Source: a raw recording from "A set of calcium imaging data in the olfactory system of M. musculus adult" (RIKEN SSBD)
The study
In vivo two-photon GCaMP imaging at several levels of the adult mouse olfactory system, comparing activity during nasal airflow (natural breathing, artificial sniffing or continuous flow) and during odors at several dilutions.

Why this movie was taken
One of a series with benzaldehyde or valeraldehyde under periodic or continuous airflow. This trial is labelled benzaldehyde 1:100, periodic airflow, one artificial sniff per 0.6 s (inferred from the file label and signals). It shows olfactory bulb mitral/tufted cells, inferred to be their dendrites in glomeruli; GCaMP variant and genotype are not recorded. Both panels show the same 509 x 24 µm strip, 0.66 µm per pixel. Top: gray fluorescence, fixed contrast. Bottom: dF/F against the mean of 47-52 s: black no change, red +30%, yellow +80%, white +150% or more, blue -25%, cyan -50%. The excerpt has 207 frames, 0.106 s apart, each the mean of 3 scans, 47.0-68.8 s of a 76 s recording. Odor onset, about 54 s, is only inferred from other trials. Blurring limits fine detail; the detector offset is not subtracted, and motion and bleaching are uncorrected.

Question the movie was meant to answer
How, if at all, does fluorescence along the strip change over time with pulsed airflow and the odor?

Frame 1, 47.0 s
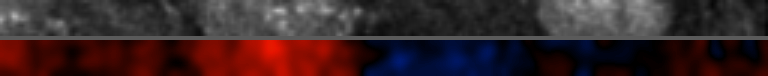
The strip probably crosses several glomeruli of the olfactory bulb, where mitral and tufted cells spread their apical dendritic tufts. Each glomerulus gathers axons from olfactory sensory neurons expressing one receptor type. Their glutamate excites the tufts, while periglomerular and other interneurons restrain them, so GCaMP reports dendritic calcium as a slowed, indirect readout of input plus local inhibition. Other work shows that many sensory neurons also respond to the mechanical force of airflow [PMC12506969], so sniffing alone can drive glomeruli rhythmically. The experiment asks how 0.6 s air pulses pattern this activity, and what benzaldehyde then does to it.

Odor is not expected until about 54 s, so this should be the air-only state, and the territories already differ. A broad territory about 105 µm wide, dotted with bright processes, stands nearly 20% above its 47-52 s mean, and about 30% at its brightest spots. The dim neighbouring neuropil lies about 5% below its own mean, and the compact, evenly bright glomerulus beyond it, about 90 µm wide, is at its mean despite strong resting fluorescence, which reflects indicator amount and dendrite density as well as calcium. Because that mean averages over many sniffs, the raised territory is probably caught near a sniff-driven peak and the lowered one in a trough or under inhibition; one frame cannot separate these from spontaneous activity.

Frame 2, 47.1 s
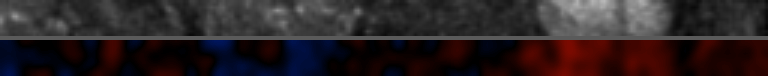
The two strong territories swap within one frame. The broad, process-dotted territory falls from nearly 20% above its mean to just below it, while the compact glomerulus rises from its mean to about 9% above. The dim neuropil between them recovers from about 5% below its mean to its mean, so this is not a uniform brightness change. If it is neural, the glomeruli may be peaking at different phases of the air pulse. In other work, mitral and tufted cells lock to different sniff phases, set by receptor input timing and local inhibition.

However, a drop this large in 0.1 s is fast for GCaMP, whose signal usually lingers as calcium clears and unbinds. The dark seam across the compact glomerulus is present with nearly the same contrast in both frames and the tissue does not shift sideways, so gross movement is unlikely, though a slight pulse-linked change of focus is not excluded. Only repetition at 0.6 s intervals would support a sniff-peak reading.

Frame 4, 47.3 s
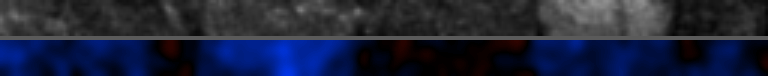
The glomeruli keep falling out of step, each dropping from its own high point at a different moment. The broad territory leads, sinking to nearly 20% below its mean at 47.2 s and staying low, only slightly relieved, at 47.3 s. The compact glomerulus is still about 5% up at 47.2 s, then falls to about 7% below its mean one frame later. The dim neuropil between them rises briefly, by about 6%, at 47.2 s and returns to its mean.

Such staggered declines would fit tufts losing calcium after receptor input from an air pulse wanes, with glomerulus-specific delays. Periglomerular inhibition could hasten the decline, but it is not resolved here.

The seam and most bright processes hold their places, so a large lateral shift is unlikely. However, one thin process beside the broad territory sharpens, so a small focal change may still contribute. Only about half of a 0.6 s cycle has passed, so rhythmic locking remains untested.

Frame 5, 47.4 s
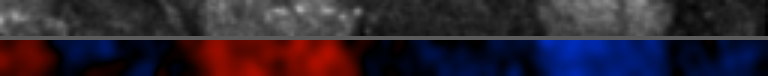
The tufts in the broad, process-dotted territory reload with calcium within about 0.1 s, swinging from about 13% below their mean to about 15% above it. The outermost tissue at the near end of the strip also turns from about 9% below its mean to 10% above, so these two probably receive excitation at a similar phase; the inner near-end tissue is still just below its mean. The likely driver is a new volley of glutamate from airflow-sensitive sensory axons. A rise this quick is easier for GCaMP to follow than the equally abrupt earlier fall.

The compact glomerulus instead sinks further, to about 12% below its mean, and the dim neuropil slips slightly under its own. The compact tufts may still be clearing calcium after their later peak, or be held down by inhibition.

The broad territory's bright processes brighten in place, arguing against a large sideways shift, but pulse-locked focal movement could still produce opposite changes. This second high comes about 0.4 s after the first frame's; without both peaks, that interval neither confirms nor excludes a 0.6 s cycle.

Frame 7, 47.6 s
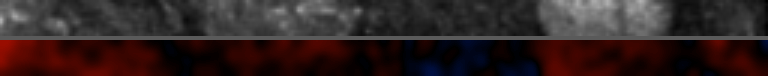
The glomeruli repeat their staggered sequence, the first real sign of a cycle. Tufts in the broad, process-dotted territory and in the outermost near-end tissue reach about 20% above their means at 47.5 s, with the inner near-end neuropil between them rising to about 12%. One frame later the broad territory falls to about 5% above its mean, while the compact glomerulus swings from about 9% below its mean to 6% above. The near end declines more slowly.

The same hand-over occurred at 47.0-47.1 s, about 0.5 s earlier. With 0.1 s sampling and one repeat, that is close to the 0.6 s pulse. Receptor input timing and local inhibition could set the compact tufts' lag.

The compact glomerulus's seam grows only slightly shallower at 47.5 s and recovers at 47.6 s, and the tissue stays in place. Slight cyclic focal motion could contribute to this rhythm, but it is less likely than neural drive to make neighbouring territories change in opposite directions.

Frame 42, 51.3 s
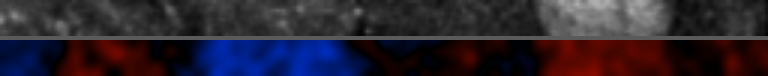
The glomeruli have kept the same pulse-paced rhythm, with no lasting change in level, as expected before odor. In the latest cycle, the broad territory's tufts rise from about 19% below their mean at 50.8 s to about 18% above at 51.1 s, then fall to about 13% below by 51.3 s. The compact glomerulus is 9-13% low at 51.0-51.1 s and about 10% high at 51.3 s, lagging by roughly 0.2 s. The near-end tissue is also split: its outermost part is falling with the broad territory while its inner part is still raised. The 51.2 s pattern closely matches that at 47.6 s, and 3.6 s is six 0.6 s pulses, so locking to airflow is now much more likely than spontaneous activity.

Airflow-sensitive sensory axons probably drive each volley, with glomerulus-specific input delay and inhibition setting the phase. The compact glomerulus's seam stays visible through both high and low phases, which argues against a large focal shift, but the fast falls mean slight pulse-locked motion may still contribute.

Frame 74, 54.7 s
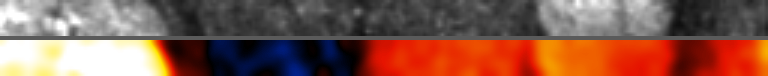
Benzaldehyde has very probably reached the sensory axons. The strip leaves its pulse-paced state, and the glomeruli are recruited selectively and in sequence. Tufts at the near end go from slightly below their mean at 54.4 s to about 40% above in the outermost part and 80% in the inner part at 54.5 s, and large parts pass 150% by 54.6 s. The dim neuropil beside the compact glomerulus follows at 54.6 s, reaching about 30% and then 36%, and the compact glomerulus climbs through about 22% to 43% by 54.7 s, a phase when it was previously low. These rises stop at sharp borders with processes in place, so focal motion cannot readily explain them. The order may reflect receptor sensitivity and local circuit delays.

The broad territory still peaked at about 20% at 54.1 s. Its next rise came early, about 0.4 s later, reached only about 10%, and by 54.7 s had fallen slightly below its mean while the near end surged. Inhibition from active neighbours could cut it short; the early start suggests that airflow timing may have shifted too. The dim neuropil now looks like a glomerulus of its own.

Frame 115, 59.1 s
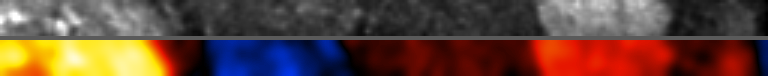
The mitral/tufted dendrites have passed from the onset burst into a pulse-modulated state that differs between glomeruli. Near-end tufts keep raised calcium, below the earlier 150%-plus burst: the outermost part swings from about 26% above its mean at 58.6 s to nearly 100% at 59.0 s, and the inner part from about 58% to 128%. Because they fall steeply within 0.2 s, this plateau probably needs renewed sensory input at each pulse, not just slow GCaMP decay. Receptor adaptation or growing inhibition could explain the weakening.

The compact glomerulus keeps a smaller elevation, cycling between about its mean and 30% above. The dim glomerulus responded only briefly: it was back near its mean by about 55.1 s and has since stayed within about 10% of it.

The broad territory was weakened, not silenced. Its peaks fell from about 20% before odor to 6-9% at 55.2-56.4 s, then climbed back to about 16% by 58.7 s even though the near end was still active, while its troughs stayed near -20 to -25%. It also peaks about 0.1 s earlier in the pulse cycle than in air alone. Lateral inhibition that is strongest at the onset burst and then wanes would fit, but odor-altered sensory input or airflow timing is also possible.

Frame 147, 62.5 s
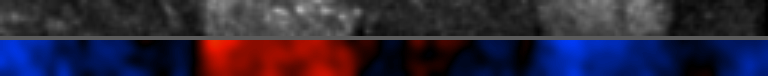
The glomeruli have left the odor-driven state, probably because benzaldehyde has stopped arriving, although its end is not marked. After a last pulse at about 60.1 s the near-end tufts emptied within roughly 0.6 s, the inner part from about 120% above its mean to its mean, and no further odor pulse followed. The broad territory, whose peaks had regained about 20% by 59.4-60.0 s, was then briefly suppressed: its 60.7 s peak stayed about 13% below its mean and its 61.1 s trough reached -34%, the deepest so far. Inhibition or sensory adaptation that outlasts the odor could explain this.

By 62.5 s the broad territory has recovered, swinging from about 26% below its mean at 62.2 s to 19% above. The compact glomerulus and its dim neighbour again peak about 0.25 s after it.

The near-end tufts now stay between about 17% below their mean and near it. The outermost part's pulse rhythm is about half its air-only size and peaks roughly 0.2 s later than the broad territory, with which it previously peaked together. Adapted sensory neurons could explain the weakness, since in other work odor and airflow responses share the cAMP pathway [PMC12506969]; lingering presynaptic or local inhibition is an alternative.

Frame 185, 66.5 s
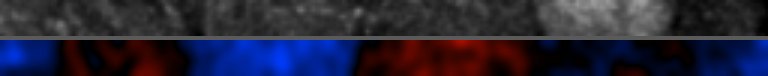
The glomeruli have settled back into airflow-driven alternation, but they have not all recovered equally from the odor. Tufts in the broad territory swing from about 21% below their mean at 65.8 s to 28% above at 66.0 s and back to 16% below by 66.5 s, so their peaks are now slightly higher than the roughly 20% seen before odor. This fits inhibition or adaptation fading.

The near-end tufts remain the exception. They stay within about 15% of their mean. The outermost part's rhythm is weak but its peaks have drifted back toward the broad territory's timing, and the inner part makes only a small, patchy rise at 66.5 s. Lasting sensory adaptation or local inhibition in this strongly driven tissue is probable, and the movie cannot separate them.

The dim glomerulus now cycles from about its mean to about 20% above, peaking with the compact one near 66.4 s; before odor its swings were only about 5% either way. The compact glomerulus spans about 22% below to 7% above, lower than before odor. These opposite shifts argue against uniform bleaching, though slow focal drift could contribute.

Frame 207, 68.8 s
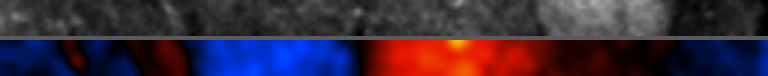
The glomeruli stay locked to the air pulses, but the dim glomerulus, between the broad territory and the compact one, now responds more strongly than at 66.5 s. Its peaks reach about 29% above its mean at 66.9 and 67.5 s, about 21% at 68.2 s and about 30% at 68.7-68.8 s, returning to about its mean between pulses. A lasting gain could come from weaker inhibition or stronger sensory input after odor. However, a few bright processes within it brighten most, one at the strip's edge passing 60%, so slow focal drift may contribute.

The broad territory still peaks first, nearly 30% above its mean at 68.5 s, exactly when the compact glomerulus bottoms out near -25%. The dim and compact glomeruli rise together about 0.25 s later, so their shared timing does not separate their inputs; their different sizes and levels do suggest separate sensory drive or inhibition.

The near-end tufts remain weak, within about 15% of their mean, with only small patchy rises.

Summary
Mitral/tufted dendrites collect sensory-axon glutamate in separate glomeruli, while local interneurons restrain them; GCaMP reports the resulting calcium. Before odor (47.0-54.4 s), air pulses probably drove the glomeruli rhythmically, with a 0.60 s period: the broad territory swung by about 20% either side of its mean, and the compact glomerulus, by about 11%, peaked about 0.2 s later.

At 54.5 s the near-end tufts rose steeply, parts passing 150% by 54.6 s, followed by the dim and compact glomeruli. The near-end response was pulse-modulated and strongest at first. It ended after a last pulse at 60.1 s, reaching its mean by about 60.8 s, and the inner tissue then stayed about 7-10% below its mean until about 65 s. The dim glomerulus lost its response by about 55.1 s. The broad territory's peaks fell to 6-9% early in the odor, recovered to about 20% by 59.4-60.0 s, then were suppressed again just after odor (trough -34% at 61.1 s).

By 62.5 s air-only alternation had resumed. The broad territory's peaks reached 25-29% from 63 s, and the dim glomerulus reached about 30% at 66.9-68.8 s. Sensory adaptation and changing inhibition are probable causes, not shown directly.

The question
The movie answers this largely. Pulsed airflow accompanies repeating, glomerulus-specific calcium changes: the 47.4 and 51.3 s frames show opposite phases, and 47.6 and 51.2 s nearly match, six pulses apart. In a companion trial of this series with continuous airflow, the pre-odor rhythm is almost absent, which ties it to the pulses. From 54.5 to about 60.5 s, a large response consistent with benzaldehyde is added in selected glomeruli, and a repeat trial shows the same near-end burst, compact response and early weakening of the broad territory. Dips every 0.6 s show that pulses still modulate it. From about 62 s the airflow rhythm dominates again, with altered amplitudes.

Odor timing is inferred and no pulse trace is shown. No meaningful pulse-locked sideways motion is found, but slight focal motion could contribute to the small oscillations, hardly to the selective onset. The unsubtracted offset makes percentages unsafe to compare between glomeruli.

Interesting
1. The near-end tissue may contain two units. Its outermost part is raised with the broad territory at 47.4 s while the inner part is low; at 51.3 s this reverses. The outer rhythm is about three times larger; after odor it halves and at first lags the broad territory by about 0.2 s. Moderate confidence; test by mapping receptor-tagged axons and imaging with a static second fluorophore to exclude motion.

2. The broad territory's peaks more than halve at odor onset, recover while the odor response continues, and are suppressed again for about two pulses after it ends. This could reflect lateral inhibition, or sensory input reduced by odor. The early weakening and post-odor suppression recur in the repeat trial, with less recovery during odor. High confidence in the change, low in the cause; image sensory axons alongside tufts and locally block GABA receptors.

3. The dim glomerulus responds briefly to odor, then cycles more strongly from about 65 to 68.8 s than before odor. The repeat trial shows the brief response but no later gain, so focal drift is as likely as disinhibition or stronger input. Low confidence; repeat odor and blank trials with volumetric imaging and recorded airflow.

